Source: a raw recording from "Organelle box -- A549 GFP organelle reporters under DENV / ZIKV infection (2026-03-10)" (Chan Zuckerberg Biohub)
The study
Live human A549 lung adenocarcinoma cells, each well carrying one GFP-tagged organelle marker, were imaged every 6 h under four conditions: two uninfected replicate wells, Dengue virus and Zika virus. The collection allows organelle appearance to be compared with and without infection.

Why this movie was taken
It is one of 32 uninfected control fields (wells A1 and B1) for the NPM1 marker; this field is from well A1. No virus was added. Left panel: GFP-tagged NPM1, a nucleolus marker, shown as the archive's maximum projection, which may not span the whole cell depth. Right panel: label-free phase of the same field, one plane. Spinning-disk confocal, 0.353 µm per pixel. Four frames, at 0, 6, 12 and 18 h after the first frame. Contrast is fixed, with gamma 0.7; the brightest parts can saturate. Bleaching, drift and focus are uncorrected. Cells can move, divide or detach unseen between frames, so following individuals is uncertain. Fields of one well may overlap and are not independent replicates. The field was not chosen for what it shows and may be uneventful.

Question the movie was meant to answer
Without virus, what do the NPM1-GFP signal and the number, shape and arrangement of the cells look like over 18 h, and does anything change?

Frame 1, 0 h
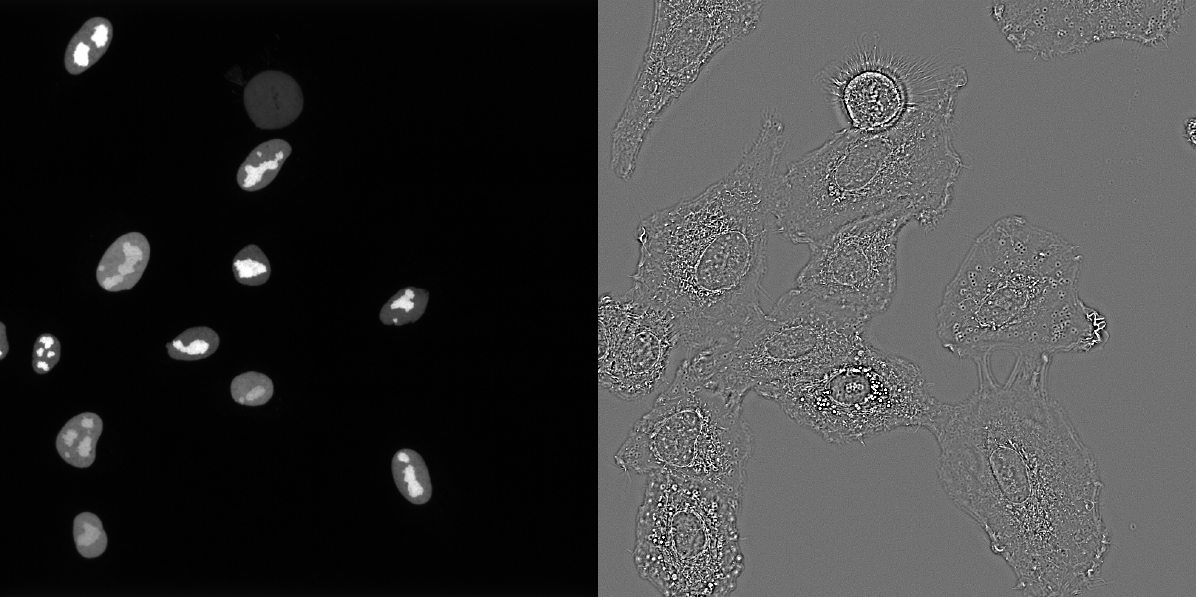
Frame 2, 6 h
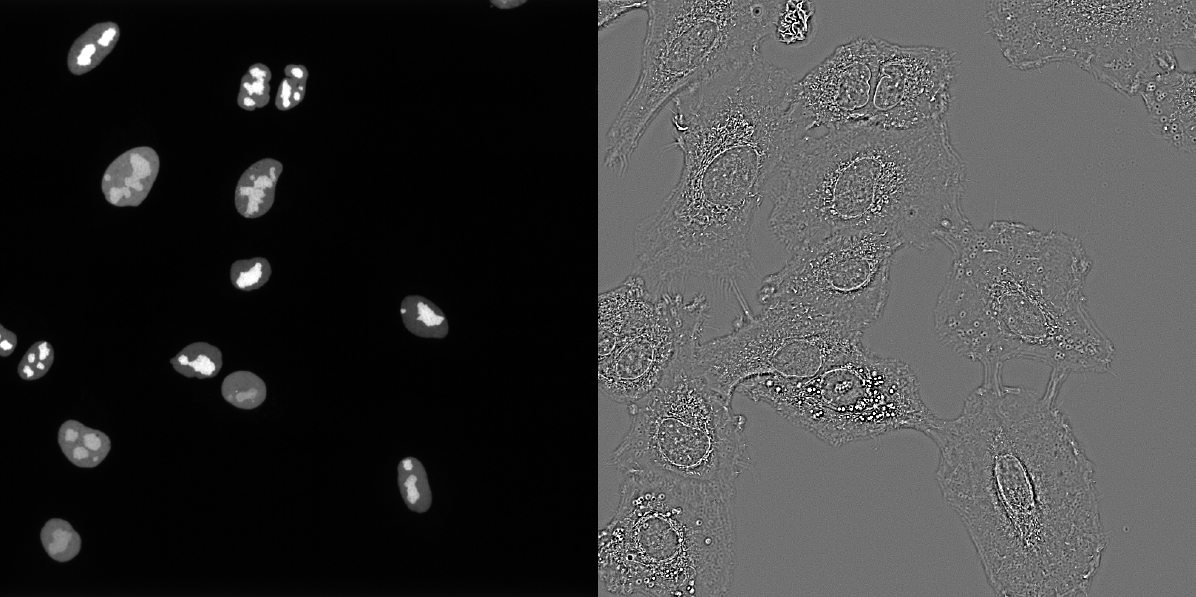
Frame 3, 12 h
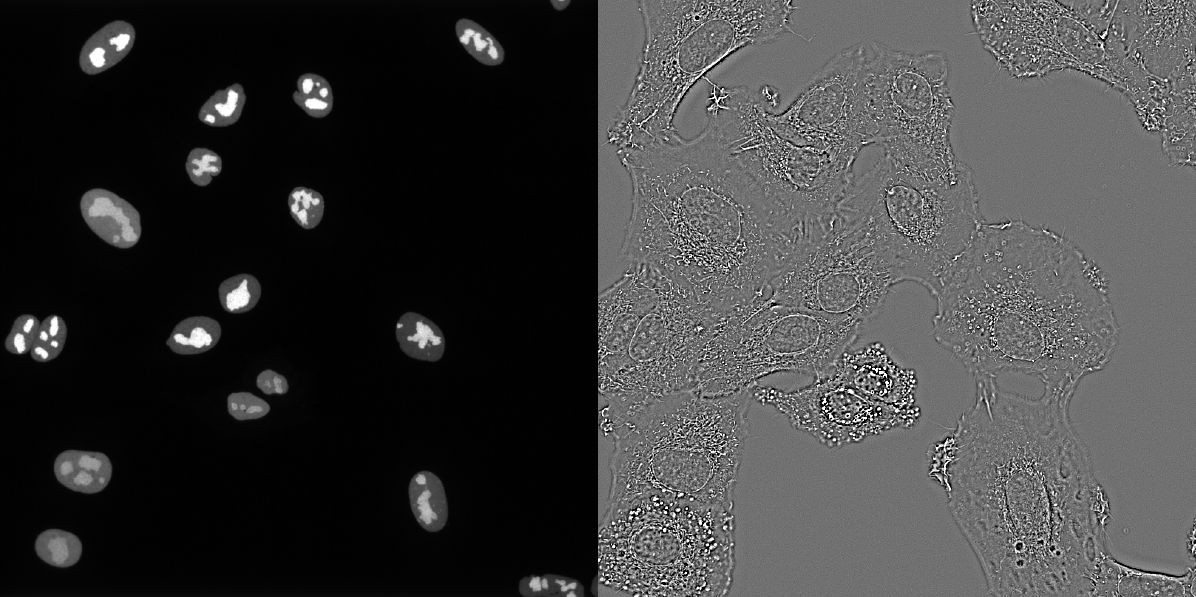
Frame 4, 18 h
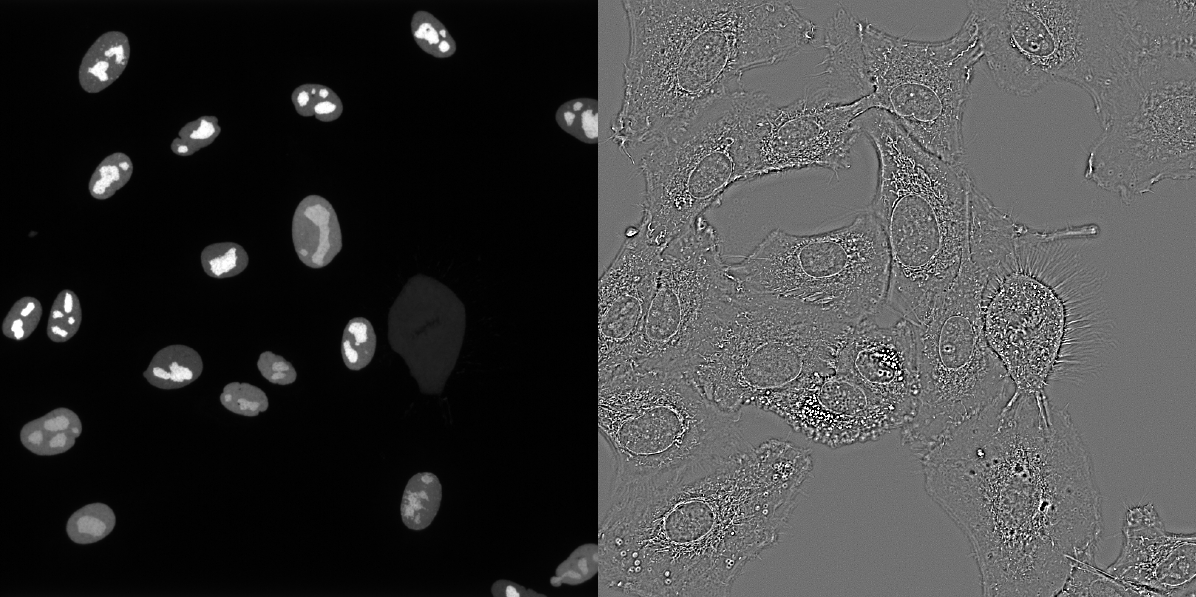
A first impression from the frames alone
A stable, apparently inherited weak-enrichment NPM1 state. Seen: several nuclei keep a bright nucleoplasm with a dim nucleolus through all frames, and both presumed daughters of one such cell show the same after division. Notes measured overlapping summed signal. Known: NPM1 nucleolar retention depends on rRNA, oligomerisation and phosphorylation. Inference: passing through full mitotic mixing and returning the same way implies a cell-level setting, for example rRNA output, tag to endogenous NPM1 ratio, a modified tagged allele, or a subclone of the engineered line. It would bias any virus comparison that pools cells.

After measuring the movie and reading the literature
Two lasting NPM1-GFP patterns, shared by presumed sisters
In the uninfected fields measured, about a third of nuclei (77 of 240 nucleus-frames) hold the glowing nucleolar protein only weakly in the nucleolus; cells mostly keep their pattern over 6 h steps and both presumed daughters showed the mother's pattern in 5 of 5 hand-picked divisions, which would fit a mixed engineered cell line, though the cause was not tested.

What cannot be tested comes first: these movies carry no genotype, tag design or stain for untagged NPM1, and no blind test of sister pairs was run. The cause is therefore inference.

NPM1 normally concentrates in the nucleolus. In this uninfected A549 reporter, 77 of 240 nucleus-frames from four control fields retain it poorly. The first reader's nuclei are real: the large nucleus and two lower-left nuclei hold a nucleolus-to-nucleoplasm ratio of 1.7 to 2.1 for 18 h, while most neighbours stand at 3.2 to 6. The granule-rich cell goes from 1.82 to a pair at 1.84 and 1.91; summed GFP and phase fit an unfilmed division.

The reader's refutation test was a single continuum. Two groups fit far better, with a gap in 4 of 4 control fields, and both groups occur in 6 of 6 movies. A third group is favoured in the 18 h subset, so 'exactly two' is not claimed.

Of 103 automatic links, 98 keep their class; three mismatches look like swaps, one strong nucleus drops as its nucleolus turns speckled, and one is unresolved. In 5 of 5 hand-picked divisions both presumed daughters matched the mother: 3 weak mothers with 6 weak daughters, 2 strong mothers with 4 strong daughters. Only two were caught close to mitosis. Thirteen of 13 hand-picked presumed-sister pairs matched. Hand-picking inflates this, and an ambiguous neighbouring pair in other2 may be a counterexample.

Could processing make this? Gamma was undone, and clipping shrinks the gap. Bleaching or field focus would affect neighbours together. A projection that missed nucleoli could lower the ratio, but should not raise nucleoplasmic signal (median 0.25 weak, 0.16 strong) or persist through four frames with sharply outlined nucleoli. Absolute ratios are not true partition coefficients. Four frames 6 h apart do leave identity uncertain.

Total GFP medians are similar (411, 451) and the weak ratio is flat with concentration, against simple overexpression; yet the strong ratio falls with concentration (rho -0.43), so level contributes there. Stress relocates NPM1, but weak cells divide. The simplest account is a mixed reporter line: tagged populations contain diverse alleles (PMC11037917; PMC12075812), and NPM1 localisation depends on sequence and the ratio to untagged protein. An endogenous inherited state is not excluded.

New here is only this case in this line. Practically, weak share ranged from 9/55 to 30/70 between control fields, so pooled virus comparisons should separate the classes first.

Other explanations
1. Endogenous lineage-stable setting (phosphorylation, oligomerisation, rRNA output) with a normal reporter, about 0.15. For: Tyr phosphorylation impairs nucleolar incorporation. Against: sharp gap, narrow weak ratio. Not excluded.

2. Nucleolar stress or sick cells, about 0.08. For: stress moves NPM1 out. Against: 3 weak mothers divided, total GFP is held or grows, both uninfected wells contain weak cells. No stress marker was available.

3. Expression level alone, about 0.07. For: in the strong class the ratio falls as Np rises (rho -0.43); one weak lineage is over-bright. Against: medians overlap (411 v 451) and the weak ratio is flat with Np (rho -0.07, p=0.54). Total is a projected sum, and untagged NPM1 is unseen.

4. Cell-cycle stage, about 0.05. For: nuclei with dissolving or re-forming nucleoli have low ratios. Against: the three weak main-movie nuclei keep class for all 18 h.

5. Projection, focus, display or bleaching, about 0.04. See full report.

6. Mis-tracking and pair selection. They can inflate concordance but cannot make two classes within single frames.

About 0.06 is left for causes not listed.

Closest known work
Nearest opened: PMC11037917 (passages), split-mNeonGreen tagging in iPSCs. Same: clones from tagged populations have diverse genotypes (tag, mutated tag, indel, WT), and screening is urged. Differs: no NPM1 classes in the passages read. What is left as new is only the two-class NPM1-GFP partition and its apparent persistence through division in this A549 line.

PMC12075812 (passages): imprecise integration is frequent in endogenous tagging. Differs: most positive cells showed the expected localisation; RPE1 cells.

PMC5383266 (passages): localisation of fluorescent C-terminal NPM mutants depends on mutation and on the ratio to wild-type NPM. Differs: transient transfection, cytoplasmic mislocalisation.

PMC5133708 (passages): stress moves EGFP-NPM1 to the nucleoplasm within minutes. Differs: acute, induced, blocked by reductant.

PMC13663732 (passages): Tyr17/Tyr67 phosphorylation impairs nucleolar incorporation. Differs: no stable cell classes in the passages read.

PMC5707013 (not opened; search text): NPM1 R2 variant lacking the nucleolar localisation domain; a lead.
PMC11347172 (not opened; search text): automated nucleolar-nucleoplasmic shuttling assay; method parallel.

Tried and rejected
- One continuous distribution: rejected by BIC pooled and in 4 of 4 control fields.
- Expression level as sole cause: totals overlap and the weak ratio is flat with Np, but the strong ratio is not.
- Third component: no pooled support; preferred in the 18 h subset, so exactly two classes is not proven.
- Class switching: 5 of 103 links mismatch; 3 look like swaps, 1 speckled nucleolus, 1 unresolved.
- Virus effect on weak share: 12/42 and 26/53 against 77/240, but one field each and one dimmer DENV frame; not testable.
- Not run: blind sister test, lineages in infected fields, total-NPM1, genotype.
- A published paper for this archive: not found.

